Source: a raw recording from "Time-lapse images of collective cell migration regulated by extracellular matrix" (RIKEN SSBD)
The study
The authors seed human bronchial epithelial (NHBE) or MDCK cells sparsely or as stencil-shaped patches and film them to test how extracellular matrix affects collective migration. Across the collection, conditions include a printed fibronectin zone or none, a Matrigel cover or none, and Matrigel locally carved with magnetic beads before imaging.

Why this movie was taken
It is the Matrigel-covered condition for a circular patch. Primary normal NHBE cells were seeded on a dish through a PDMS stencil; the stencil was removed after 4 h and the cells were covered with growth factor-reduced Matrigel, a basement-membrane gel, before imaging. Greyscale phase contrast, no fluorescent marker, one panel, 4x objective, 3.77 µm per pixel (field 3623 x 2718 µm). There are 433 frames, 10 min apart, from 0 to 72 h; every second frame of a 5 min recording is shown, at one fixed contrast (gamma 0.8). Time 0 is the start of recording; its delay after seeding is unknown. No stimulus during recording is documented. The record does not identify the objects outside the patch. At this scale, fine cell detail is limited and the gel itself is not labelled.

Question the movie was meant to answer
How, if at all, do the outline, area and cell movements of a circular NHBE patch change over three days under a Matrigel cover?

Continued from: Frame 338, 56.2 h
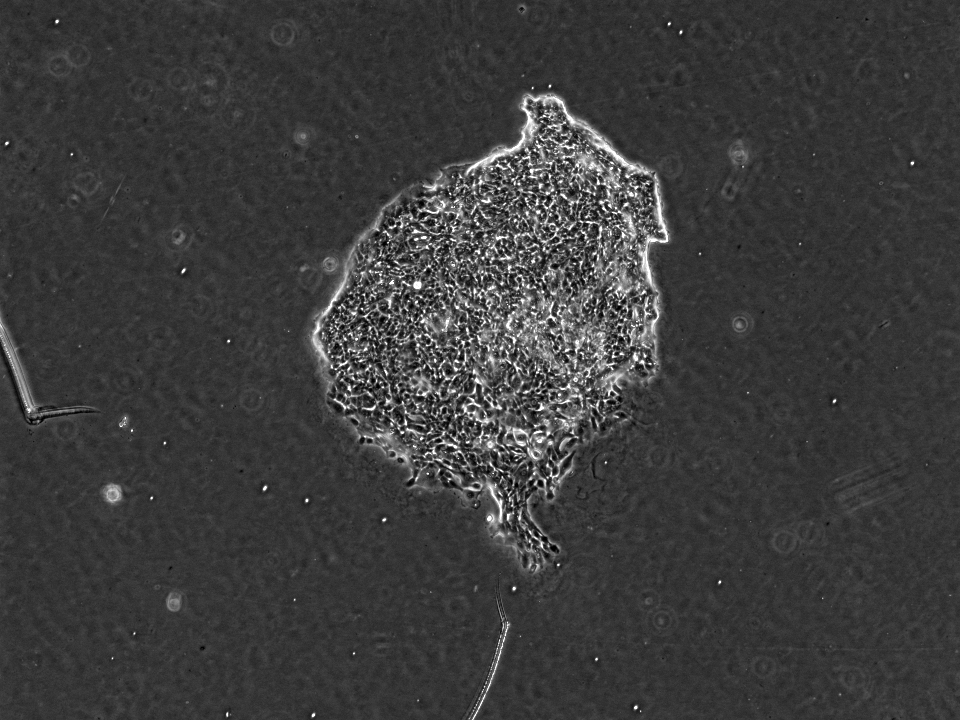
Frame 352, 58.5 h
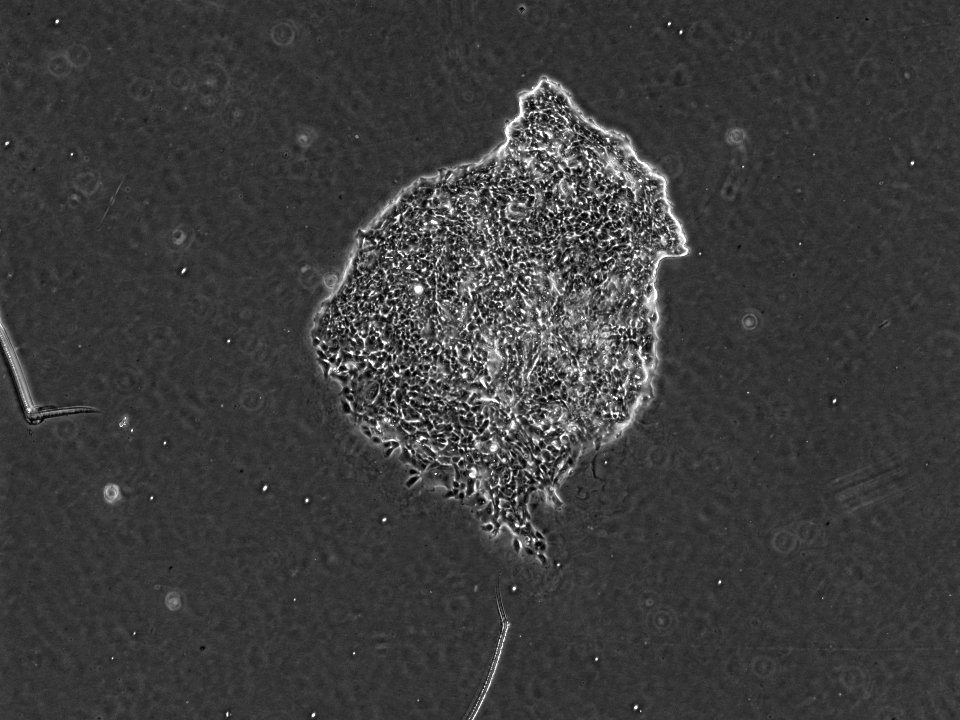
The sheet continues to turn clockwise at about 2.5° per hour, so no single front–rear axis describes it: cells climb and curve inward from the left, cross toward the right and descend the right flank at about 45 µm/h. Its upper and right margins advance while the lower left trails. The apex gains about 70 µm at a fairly steady pace and sharpens again, and the right-shoulder cusp extends roughly 90 µm. The notch below that cusp persists, probably as a pinned contractile edge. The lower-right flank, which was retreating until recently, fills its slanting, ragged margin mostly by 57.7 h and gains a smooth bright rim, as expected where the descending stream pushes into it. The upper-left rim that had let go also becomes smooth again, so its failure was brief.

At the rear, the lower-left margin withdraws by about 50 µm, and its large, loose cells separate at the edge, as neighbouring cells above stream away from it. The tail's neck merges into a broader wedge as the corner on its right fills, and its frayed end shortens slightly into nearly separate cells. Its anchorage is therefore weakening, probably because adhesions are releasing and junctions are loosening.

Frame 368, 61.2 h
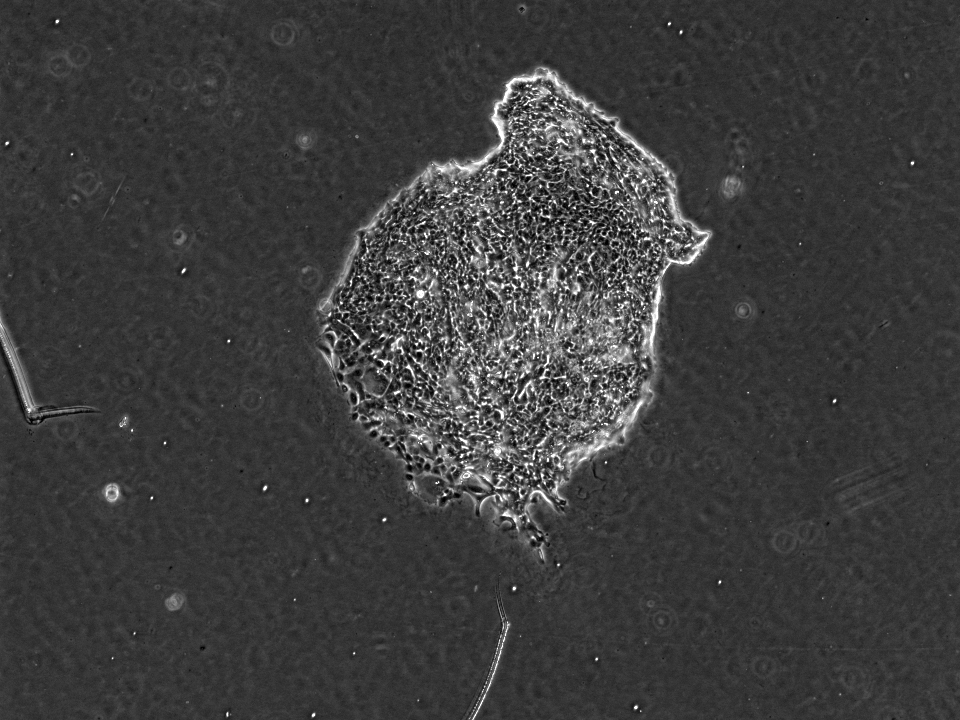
The sheet keeps circulating clockwise, and its upper-right front divides again while its lower-left margin thins. Left-side cells now move mainly inward, right-side cells descend at about 45 µm/h, and cells above the tail begin to drift downward and to the left. The right-shoulder cusp extends by about 100 µm, slowing after about 60 h, and bends upward into a small multicellular lobe on a narrow base. The apex gains only about 40 µm and widens to the left, becoming blunt. An upper-left corner advances slightly from about 59.8 h, so the concave rim between it and the apex deepens into a bay, as expected if that rim is pinned or contractile while its neighbours advance. Cells lie parallel to the upper-right rim, along the direction in which they are streaming.

At the lower left, the large cells spread apart and gaps open between them, probably because inward flow from the left flank stretches tissue whose edge cells still adhere. Along the bottom, thin arcs span remaining anchor points. The tail shrinks to a strand whose tip barely moves, so its anchorage, which I called weakening, still holds at a few cells.

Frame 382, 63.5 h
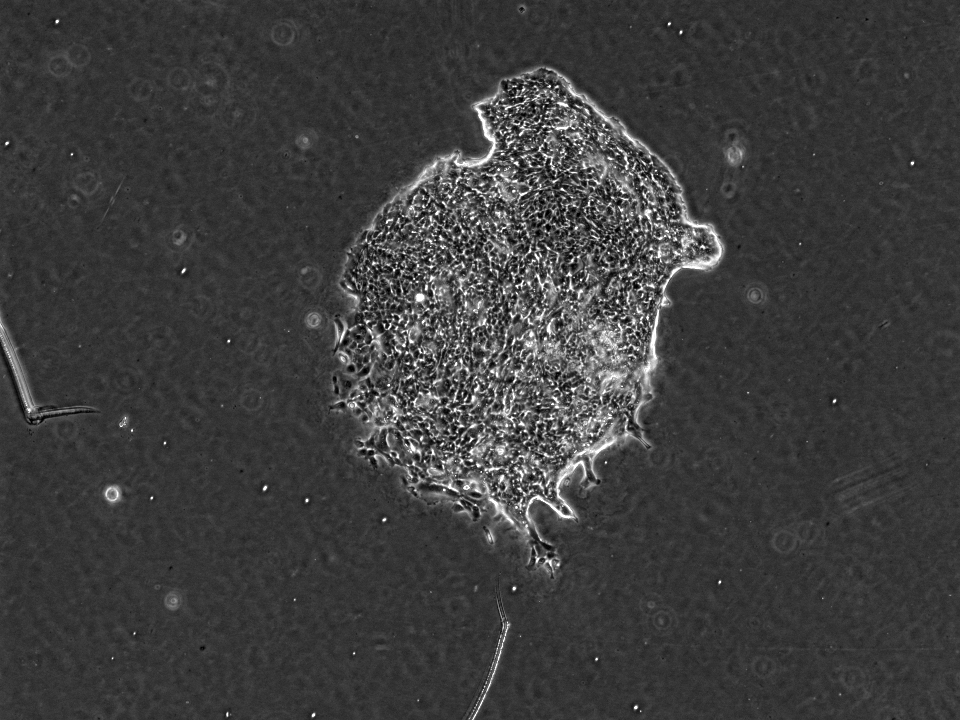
The sheet no longer pulls toward the upper right as a whole; its clockwise circulation is closing into a loop, and the left flank tears where the flow leaves it. Tissue near the apex stops rising, right-side cells still descend at about 40 µm/h, and cells along the bottom now run to the left at about 20 µm/h. On the left flank, cells move inward at about 19 µm/h: the smooth rim breaks from about 62 h and the dense sheet withdraws by roughly 80–90 µm, leaving elongated cells and gaps outside it. Junctions probably yield before some cells' matrix adhesions do.

On the upper right, the shoulder lobe gains about 40–50 µm and rounds from a pointed cusp into a knob packed with cells, so followers have filled it. Its narrow neck persists, consistent with contractile or gel constraint. The apex edge barely rises but spreads left by about 100 µm, overhanging the bay.

The lower-right rim becomes scalloped as the descending stream reaches it. Its spikes reach past the earlier margin, so they are probably new protrusions rather than retraction fibres alone. The tail tip also creeps outward and branches, suggesting that its cells crawl as well as anchor the sheet.

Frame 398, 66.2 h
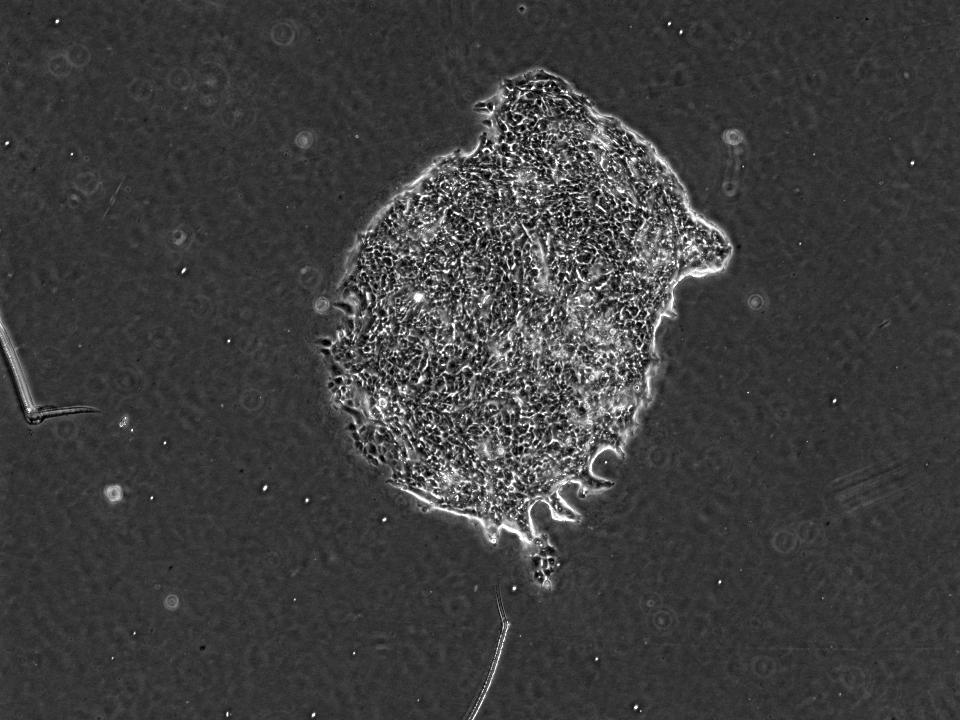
The sheet's circulation closes along its lower-left side, and the failing margin there is refilled while the upper front stalls. Cells running left along the bottom at about 20 µm/h now reach the left side, where flow changes from inward to outward. Densely packed cells move out among the loose ones along the left and lower-left margins, regaining up to about 100 µm, and from about 64.8 h the bottom left re-forms a smooth bright rim. The stretched cells I read as junction failure were therefore recoverable and probably remained as outposts that followers could rejoin. This stream, rather than local division, probably closes gaps this fast.

At the top, the apex edge gains nothing while cells inside it move to the right. Its left overhang becomes ragged, leaving a few projecting cells, and the bay beside it becomes shallower. The right-shoulder knob still advances about 40 µm, but its neck broadens into a wedge, so that constraint was temporary.

The lower-right margin tightens into deep arcs between spikes, consistent with contractile edges strung between adhesions. The tail compacts into a cell cluster and extends about 50 µm on a thin connection, favouring crawling over passive anchorage.

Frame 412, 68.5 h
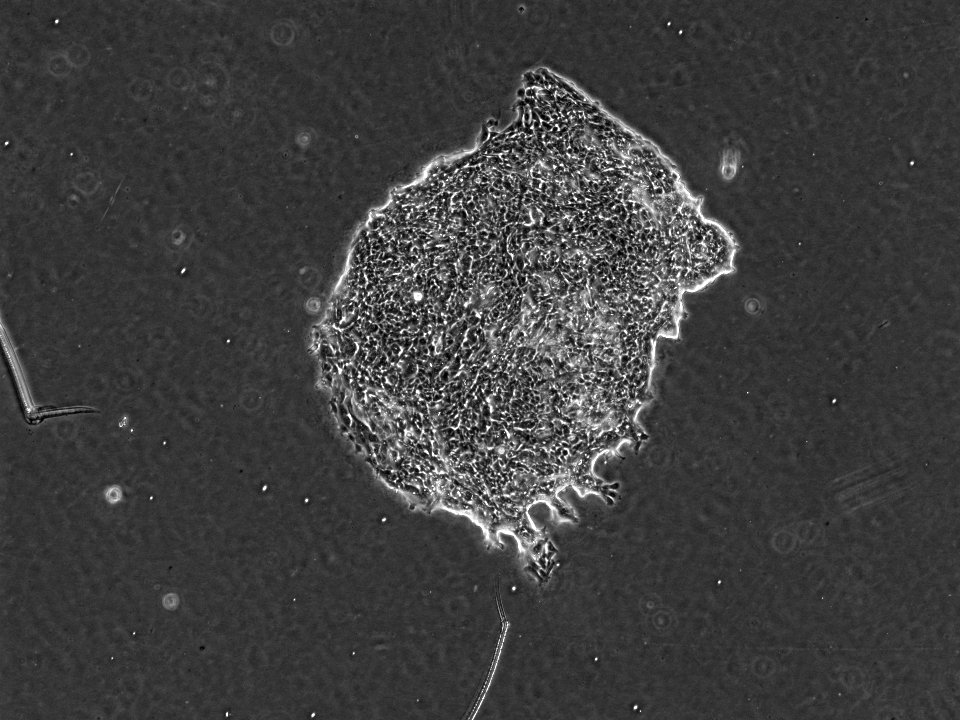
The sheet now rotates about an internal centre rather than heading in any one direction: mean drift is close to zero while the clockwise turn reaches about 3° per hour. Cells on the left move outward and upward, those at the top run right, and those on the right descend at about 40 µm/h. Densely packed cells close the ragged notch on the left flank, mostly by about 67.3 h, and the edge then creeps roughly 40 µm past its former outposts. The upper-left rim extends smooth and bright down to this region, but the leading point itself remains loose.

The apex loses its left overhang, narrowing by roughly 150 µm while its tip holds, as expected where cells stream away to the right. Cells meanwhile fill the bay beside it, so the pinned or contractile rim I inferred there was also temporary. Interior cells below the centre become elongated along the lower-left to upper-right axis, consistent with shear or tension within the rotating sheet.

On the right, the knob barely advances, but its base widens and a small stepped corner forms below. At the lower right, the spikes branch and the deepest arc opens out, suggesting protrusion between contractile spans. The tail stops extending and its cells elongate.

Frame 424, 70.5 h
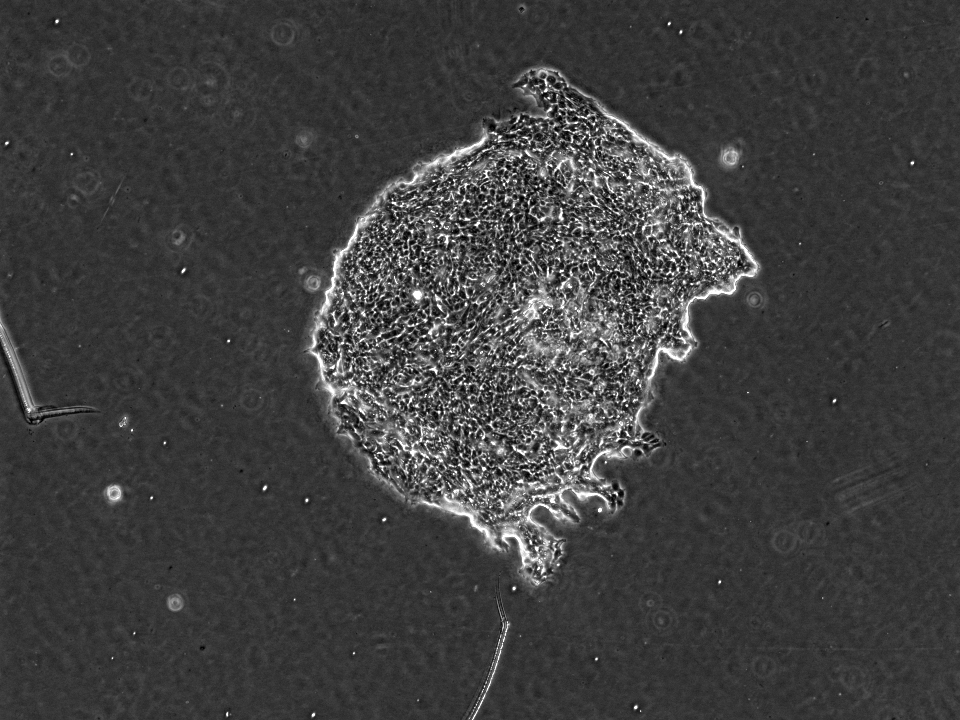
The sheet keeps rotating clockwise at nearly 3° per hour with almost no net drift, and it expands most on its right flank, where the stream from the top turns downward. The right knob extends by about 80 µm and sharpens from a rounded lobe into a point, and the stepped corner below it grows into a small hooked lobe. The topmost lower-right spike also reaches roughly 80 µm further out as a cell cluster, which favours active crawling, while the arcs between spikes largely persist, probably under contractile tension.

On the left, the loose leading cells are gathered behind a smooth bright rim with little gain, consistent with followers restoring cohesion as cells stream up along it. The apex's left side is cut back by up to about 90 µm, leaving a hooked tip that still holds, probably by adhesion, while cells within move right. The tail broadens and fills with cells with little tip advance.

Central cells remain elongated from lower left to upper right and converge near a phase-bright patch close to the centre of rotation, suggesting shear or local crowding, though height is not readable.

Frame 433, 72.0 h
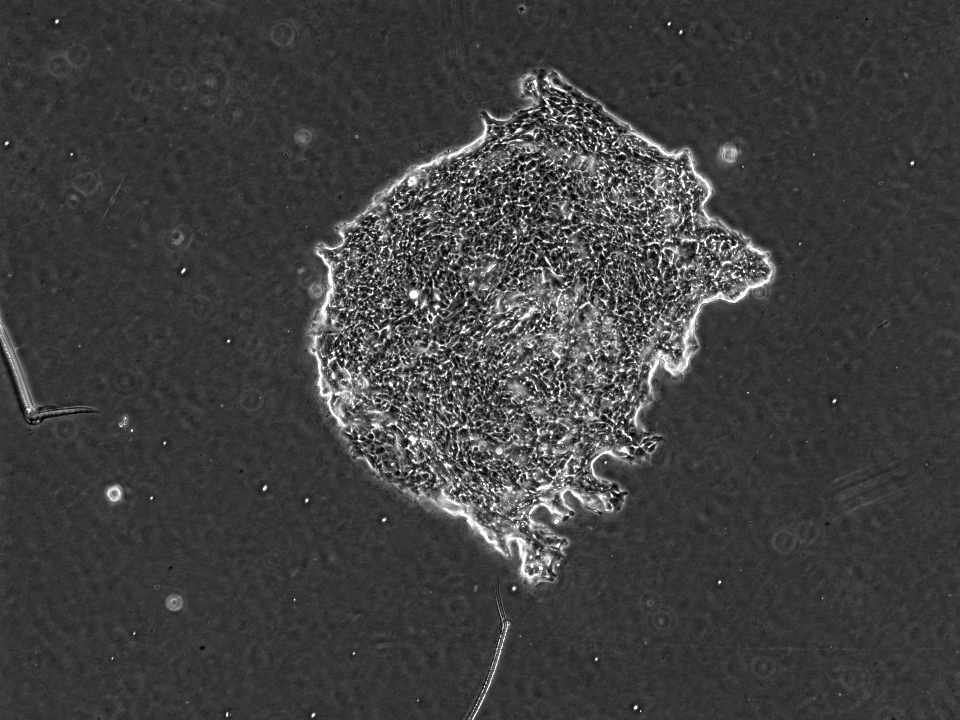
The sheet ends the movie rotating clockwise at about 3° per hour and still pushing out on its right, while its left side becomes angular under probable contraction. The right knob gains about 60 µm and fills from a point into a blunt lobe, so followers keep entering it. The hooked lobe below also extends, by roughly 70 µm, and the notch between them becomes shallower. The left side is less consolidated than I described: from about 71 h a new spike grows roughly 70 µm beyond the upper-left rim, while the rim above straightens, as expected of a contractile edge between adhesive corners. The apex and tail barely advance. Central cells stay aligned toward the upper right but move only slowly, as expected near the middle of a vortex.

Over three days, the covered island stayed largely cohesive, widened from about 1.1 to 1.7 mm and doubled its area, from about 1.0 to 2.0 mm². The fine cell texture is no sparser at the end, so cell number probably rose with area, though layering could contribute. Its cells moved up, then down, then up again before circulating. The gel therefore permits migration, but only an uncovered control could show whether Matrigel drives these movements.

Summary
Bronchial epithelial cells under Matrigel behaved as a connected, actively moving sheet. Edge cells probably crawled by gripping matrix while junctions transmitted pull to followers, with edge contraction opposing them. Cells drifted upward from the start; the sheet spread slightly to 2–3 h, then was pulled off its lower ground, with its smallest area at about 9.5 h. Interior flow reversed downward at about 13.5 h and upward again at about 32.5 h, reaching 30–35 µm/h each time. The margins followed hours later: the crescent of 18 h filled by 24 h and the rear tore by 30.7 h; lower lobes kept growing until about 35–37 h, then were mostly drawn back as the upper margin advanced. From about 51 h the right flank turned downward while the left still climbed, and the sheet became a clockwise vortex, turning at 2–3° per hour to the end. Upper and right margins fingered outward, while the lower left loosened and was refilled by about 68 h. The island ended at twice its starting area, still largely cohesive. Molecular forces and signals were not visible.

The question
Largely answered for this one island. The outline went from a smooth disc (0 h) to a crescent (18 h), a torn, lobed sheet (30.7 h), a sheet with an upper finger and lower tail (53.7 h), and an angular, many-cusped island (72 h). Area fell from 1.0 to 0.8 mm² by about 9.5 h, then rose to 2.0 mm², with a near plateau at about 43–50 h. Cell movement was collective: about 0.2 mm up, 0.4 mm down and 0.45 mm up on average, then rotation by roughly 60° after 46 h. These are flow estimates; single cells were not individually tracked. This movie does not show whether Matrigel causes any of this; that needs the uncovered patch, with replicates.

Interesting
1. The interior reversed twice, 19 h apart, before the margins did, then switched to rotation. Freely spreading MDCK sheets can form tissue-wide vortices, explained by a model of feedback between flow and cell polarity, with either handedness (PMC7498264); unconfined T84 colonies also rotate (PMC9943890). The reversals and rotation are clear here; their regularity, handedness and mechanism are uncertain. Flow maps from replicate islands with and without Matrigel, an ERK reporter and MEK or myosin inhibition would test them.

2. Advancing margins tended to be phase-brighter than retreating ones, but only weakly before 42 h and moderately later; edge raggedness did not track direction. The bright rim could be an actin cable or a thickened edge against the gel, though phase halo contributes. Confidence in the association is moderate, and in its cause low. Confocal imaging of actin and myosin, edge laser cuts and varied gel stiffness would distinguish these.

3. Area doubled, yet the cell texture stayed about as fine, so cell number probably about doubled through proliferation, with layering or rearrangement as alternatives. Confidence is moderate, because single cells are poorly resolved and the texture count is only a proxy. Nuclear labelling with counts, EdU, mitomycin C and confocal height measurements would test it.

